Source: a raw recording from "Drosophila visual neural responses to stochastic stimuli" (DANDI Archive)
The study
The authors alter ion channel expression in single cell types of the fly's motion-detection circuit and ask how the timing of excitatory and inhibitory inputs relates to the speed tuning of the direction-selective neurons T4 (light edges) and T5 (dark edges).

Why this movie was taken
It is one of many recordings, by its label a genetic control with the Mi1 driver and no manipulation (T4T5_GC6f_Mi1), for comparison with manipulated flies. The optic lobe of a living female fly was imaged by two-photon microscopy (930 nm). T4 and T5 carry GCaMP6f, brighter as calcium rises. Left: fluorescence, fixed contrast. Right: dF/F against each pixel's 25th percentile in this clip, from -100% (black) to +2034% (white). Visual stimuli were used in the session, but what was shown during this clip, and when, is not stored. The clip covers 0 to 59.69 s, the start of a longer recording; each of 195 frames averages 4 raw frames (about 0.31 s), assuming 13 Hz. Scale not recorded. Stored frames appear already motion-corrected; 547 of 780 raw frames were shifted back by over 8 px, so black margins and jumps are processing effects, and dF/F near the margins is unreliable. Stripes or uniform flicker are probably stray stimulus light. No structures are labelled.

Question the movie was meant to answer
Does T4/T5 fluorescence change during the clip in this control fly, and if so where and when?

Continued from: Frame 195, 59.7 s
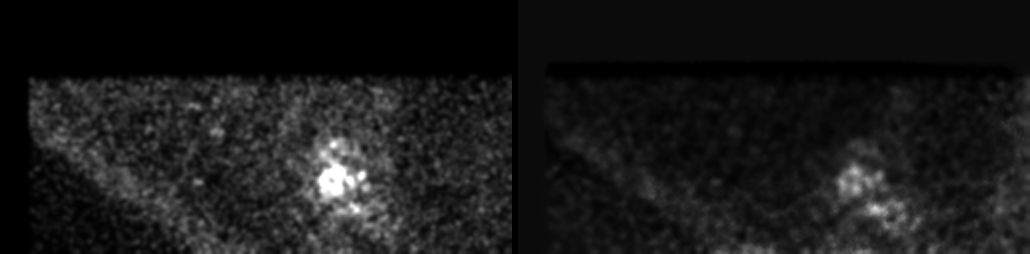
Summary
T4 and T5 compute motion direction by comparing time-shifted inputs from neighbouring points in space. From other work, Mi1 helps drive T4 with fast excitation; here that input should be intact. GCaMP6f reports calcium in T4/T5 processes.

For most of the clip, these neurons give a low, grainy signal across the neuropil, which fits low calcium, though weak responses would be lost in noise. Five times, a band of activity travels through the central zone: about 11.1-13.5, 23.4-25.5, 32.9-35.4, 45.8-47.7 and from 59.1 s to the end. The first, second and fifth sweeps run one way; the third and fourth run the opposite way along a strip nearer the zone's border. Bars, beads, rings and lobes appear as different processes light in turn. Other control flies respond at the same times, and in one with nearly still tissue similar clusters travel the same way. These are therefore most likely calcium responses to edges moving in two opposite directions. Brain movement and cropping may distort details. The neuropil-edge band also brightens and decays in place after the first sweep, though its dF/F is mostly set by a low local baseline.

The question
Yes. T4/T5 fluorescence changes strongly, locally and repeatedly in the central zone, at about 11-13, 23-25, 33-35, 46-47 and 59 s, while most of the neuropil stays near resting level between events (16.0 and 36.0 s). The 11.7, 33.8 and 59.7 s frames show it in both fluorescence and dF/F. Shared timing across flies makes a visual response by far the best reading, although the stimulus itself is not stored. Light outside the tissue rises around the first sweep here, and in other flies rises around the first, third and fifth and falls around the second and fourth, so light edges (T4) probably alternate with dark edges (T5). The neuropil-edge band roughly doubles or more near 13 s and fades over several seconds. One control clip says nothing about speed tuning.

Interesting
1. Opposite sweeps light different strips of the central zone. They are probably lobula plate layers with opposite preferred directions (PMC5582866). The reversal is clear; the layer identity is not. Mark the layers anatomically and show edges in four directions with recorded timing.

2. The neuropil-edge band peaks about a second after the first sweep and fades slowly in place, and a ring appears in it at 25.5 s. It may hold T4/T5 cell bodies with slower calcium. Confidence is low. A nuclear marker and a high-resolution z-stack would test this.

3. Successive sweeps in one direction follow similar paths but light different processes. This could separate T4 from T5 terminals, or reflect small movements of the plane. It is a guess. Image T4 and T5 with separate drivers and a calcium-independent red marker.

